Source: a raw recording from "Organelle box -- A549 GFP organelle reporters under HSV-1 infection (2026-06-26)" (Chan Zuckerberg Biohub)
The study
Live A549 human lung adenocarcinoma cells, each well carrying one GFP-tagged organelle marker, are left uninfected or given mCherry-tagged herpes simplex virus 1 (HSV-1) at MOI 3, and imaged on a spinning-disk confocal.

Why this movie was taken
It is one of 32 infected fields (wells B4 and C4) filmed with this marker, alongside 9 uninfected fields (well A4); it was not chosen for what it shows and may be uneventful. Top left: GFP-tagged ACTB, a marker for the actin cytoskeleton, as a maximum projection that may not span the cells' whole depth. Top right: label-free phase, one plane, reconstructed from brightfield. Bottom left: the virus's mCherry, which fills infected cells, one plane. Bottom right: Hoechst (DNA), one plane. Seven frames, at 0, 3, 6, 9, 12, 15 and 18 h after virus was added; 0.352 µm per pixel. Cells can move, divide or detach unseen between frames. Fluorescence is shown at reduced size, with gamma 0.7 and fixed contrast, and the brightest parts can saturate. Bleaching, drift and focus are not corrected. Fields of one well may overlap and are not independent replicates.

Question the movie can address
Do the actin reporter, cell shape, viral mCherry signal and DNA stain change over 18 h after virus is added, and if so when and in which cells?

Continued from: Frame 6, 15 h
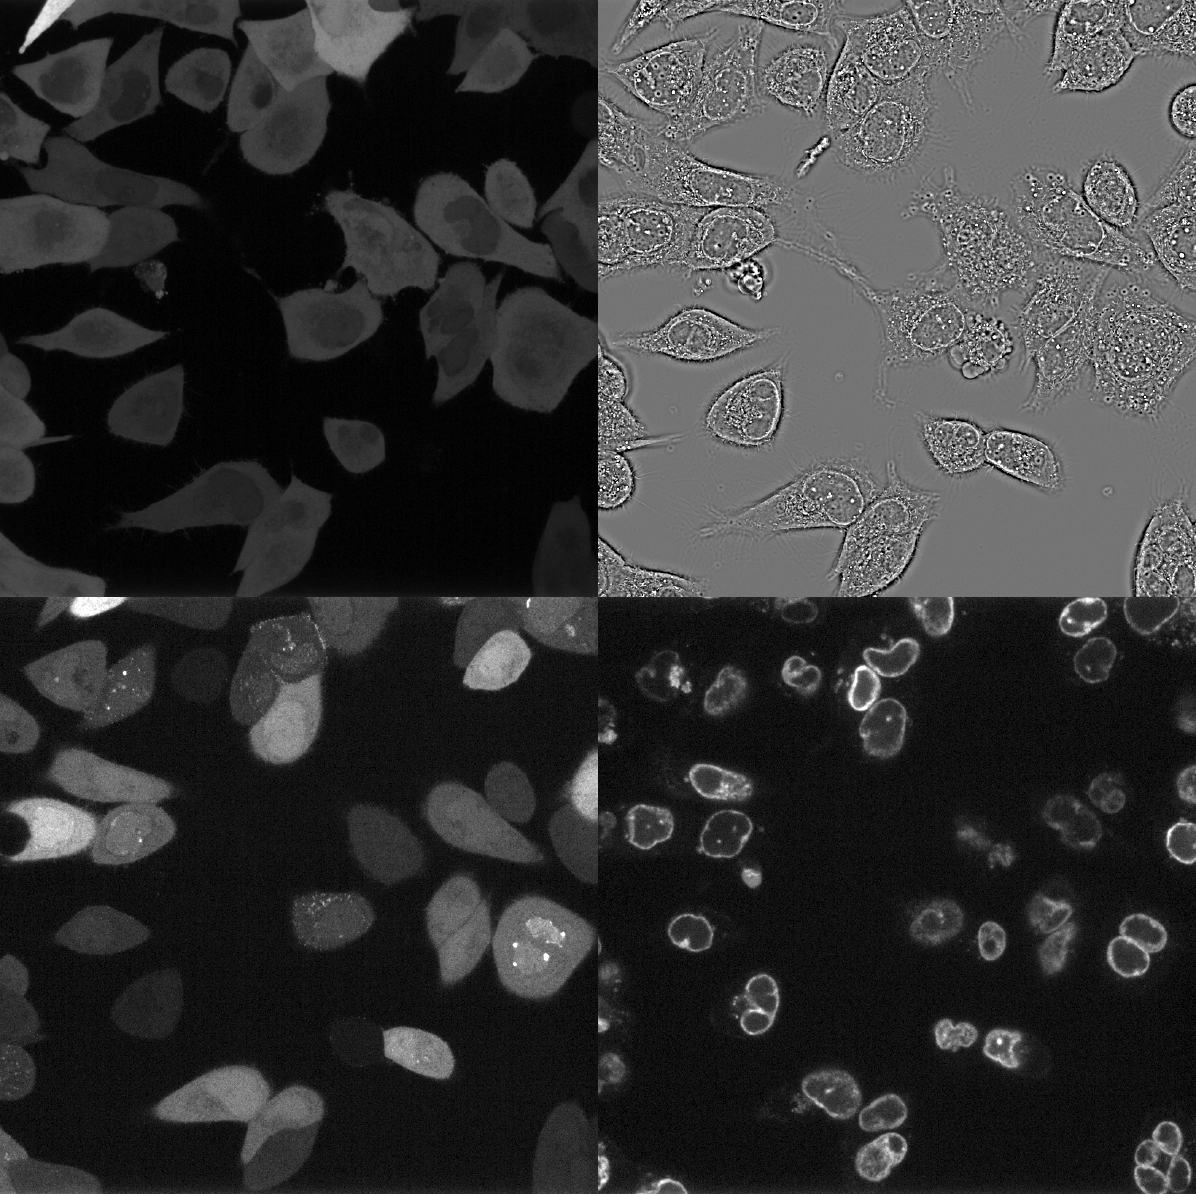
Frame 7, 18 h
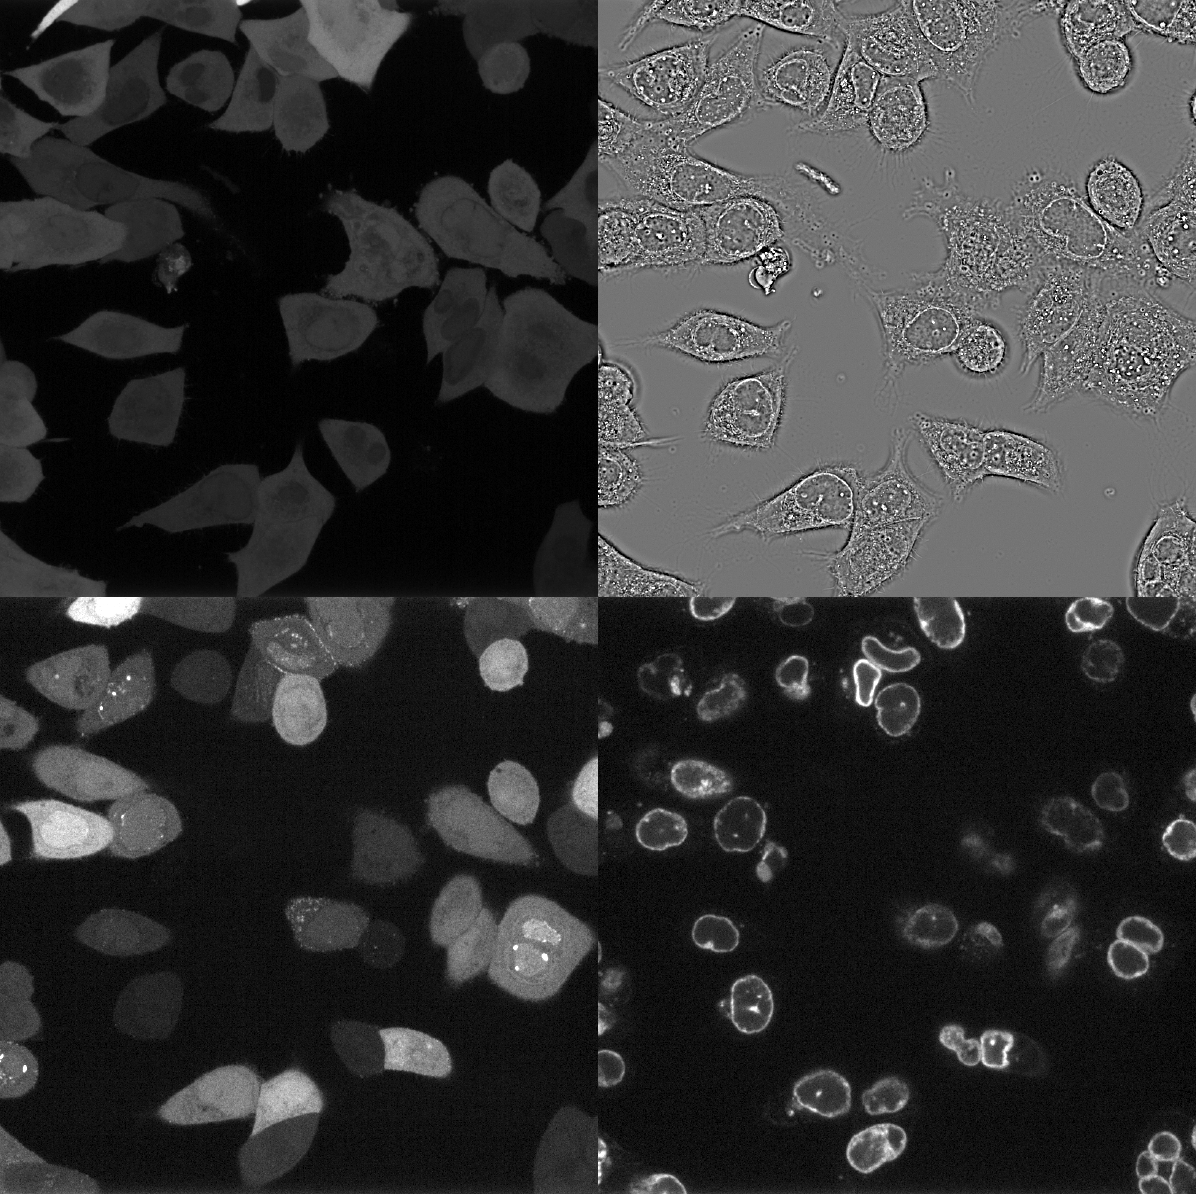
Late infection is now changing the nuclear barrier to actin in some cells. In at least four spread cells (the triangular cell, the pair's elongated neighbour, the brightest left-cluster cell and the lower spindle), ACTB was lower in the nucleus at 15 h and now nearly matches the cytoplasm, leaving only a thin dark nuclear outline. Import, weakened export or a leakier envelope could each cause this; other infected nuclei, including the binucleate cell's, still exclude ACTB. mCherry also exceeds the cytoplasm in many nuclei.

Shape goes both ways. Two mCherry-bright cells, one below the upper cluster and one at the upper right, have retracted into near-spheres, so contraction or lost adhesion is winning there. The spiky oval cell and the lower-right pair are instead polygonal and spread. The blebbing ACTB-negative cell has become a smooth sphere with faint mCherry, so its blebbing was reversible and it is probably infected.

The oval cell's lobed nucleus now appears as one hollow oval with some DNA left inside, perhaps because compartments merged, though a shifted plane could mimic this.

Sharp mCherry boundaries between bright and dim neighbours argue against widespread fusion. ACTB still shows no obvious new fibres, and most cells remain attached.

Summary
HSV-1 turns the host nucleus into a site of viral replication while actomyosin contraction, protrusion and adhesion continue to set cell shape. At 0 h, A549 cells were spread, with textured nuclei and no detectable viral mCherry. By 3 h many were contracting, and some blebbed. Faint mCherry and the first hollow nuclei appeared at 6 h, when rounding was widespread. From 9 to 18 h mCherry rose and became detectable in most cells (about two thirds of nuclei at 9 h, nearly all at 18 h), while more nuclei kept Hoechst mainly at the rim, probably because viral replication compartments displaced chromatin. Many contracted cells partly respread between 9 and 15 h, so infected cells could still build adhesions. At 18 h a few mCherry-bright cells rounded again, most stayed attached, and in several spread cells ACTB entered nuclei that had excluded it. Diffuse ACTB dominated throughout, with spikes and blebs its clearest early structural changes. Uninfected fields did the opposite: cells spread, divided and filled gaps, with no mCherry and nuclei that stayed textured. The contraction therefore goes with the virus inoculum rather than with imaging, although all uninfected fields come from one well.

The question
Largely answered for timing. Cell shape changes first, by 3 h: ACTB-marked cells cover about 53% of the field at 0 h, 36% at 9 h and 44% at 15 h, so recovery is partial; in two uninfected fields coverage roughly doubles over 18 h. Viral mCherry becomes detectable at 6 h, broadens at 9 h and is strong but uneven at 15 and 18 h. Hoechst shifts from textured to marginated in some nuclei at 6 h and in many by 18 h, including cells with weak mCherry. ACTB follows cell shape, with spikes and blebs early and smoother margins later, and late on it enters some nuclei. It shows no obvious new fibres; basal filaments may lie outside the projection. ACTB also dims over 18 h, by about a third here and less in the uninfected fields, so bleaching probably explains part of it. What in the inoculum triggers the early contraction, before reporter is visible, remains open.

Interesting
1. Between 15 and 18 h, ACTB rose from roughly 60-75% of the perinuclear level to 85-100% in the nuclei of four spread, infected cells, while uninfected nuclei stayed near half. Late infection may alter actin import or export, or make the envelope leaky. Confidence is high for the change, low for its cause. Confocal stacks with an inert nuclear-excluded marker and filament staining would separate these.

2. One infected cell apparently entered mitosis at 6 h, formed two bodies at 9 h and became one broad cell with two DNA masses by 15 h. Infection may disturb division, as ICP0 does in other work [PMC3447814]. Confidence is low to moderate, since fusion or overlap remains possible and the strands were dimmer than uninfected mitotic chromosomes. Imaging every five minutes with labelled histone and membrane would decide.

3. The large binucleate cell came from two bodies that were clearly separate at 6 h and one at 9 h. Its nuclei then carried different mCherry patterns at 15 and 18 h: a broad patch in one, discrete bright spots at the other. Local fusion is possible, but the two shared one continuous outline at 0 and 3 h, so a connected pair may have parted and rejoined. Confidence is moderate for the joining, low for fusion; membrane labelling would tell.

4. The spiky oval cell's nucleus went from several hollow lobes at 9 to 15 h to one hollow oval at 18 h, despite weak mCherry. Replication compartments may expand independently of reporter strength. Confidence is moderate for the uncoupling, low for merging, because one plane can mislead. Z-stacks with ICP8 and lamin staining would test it.

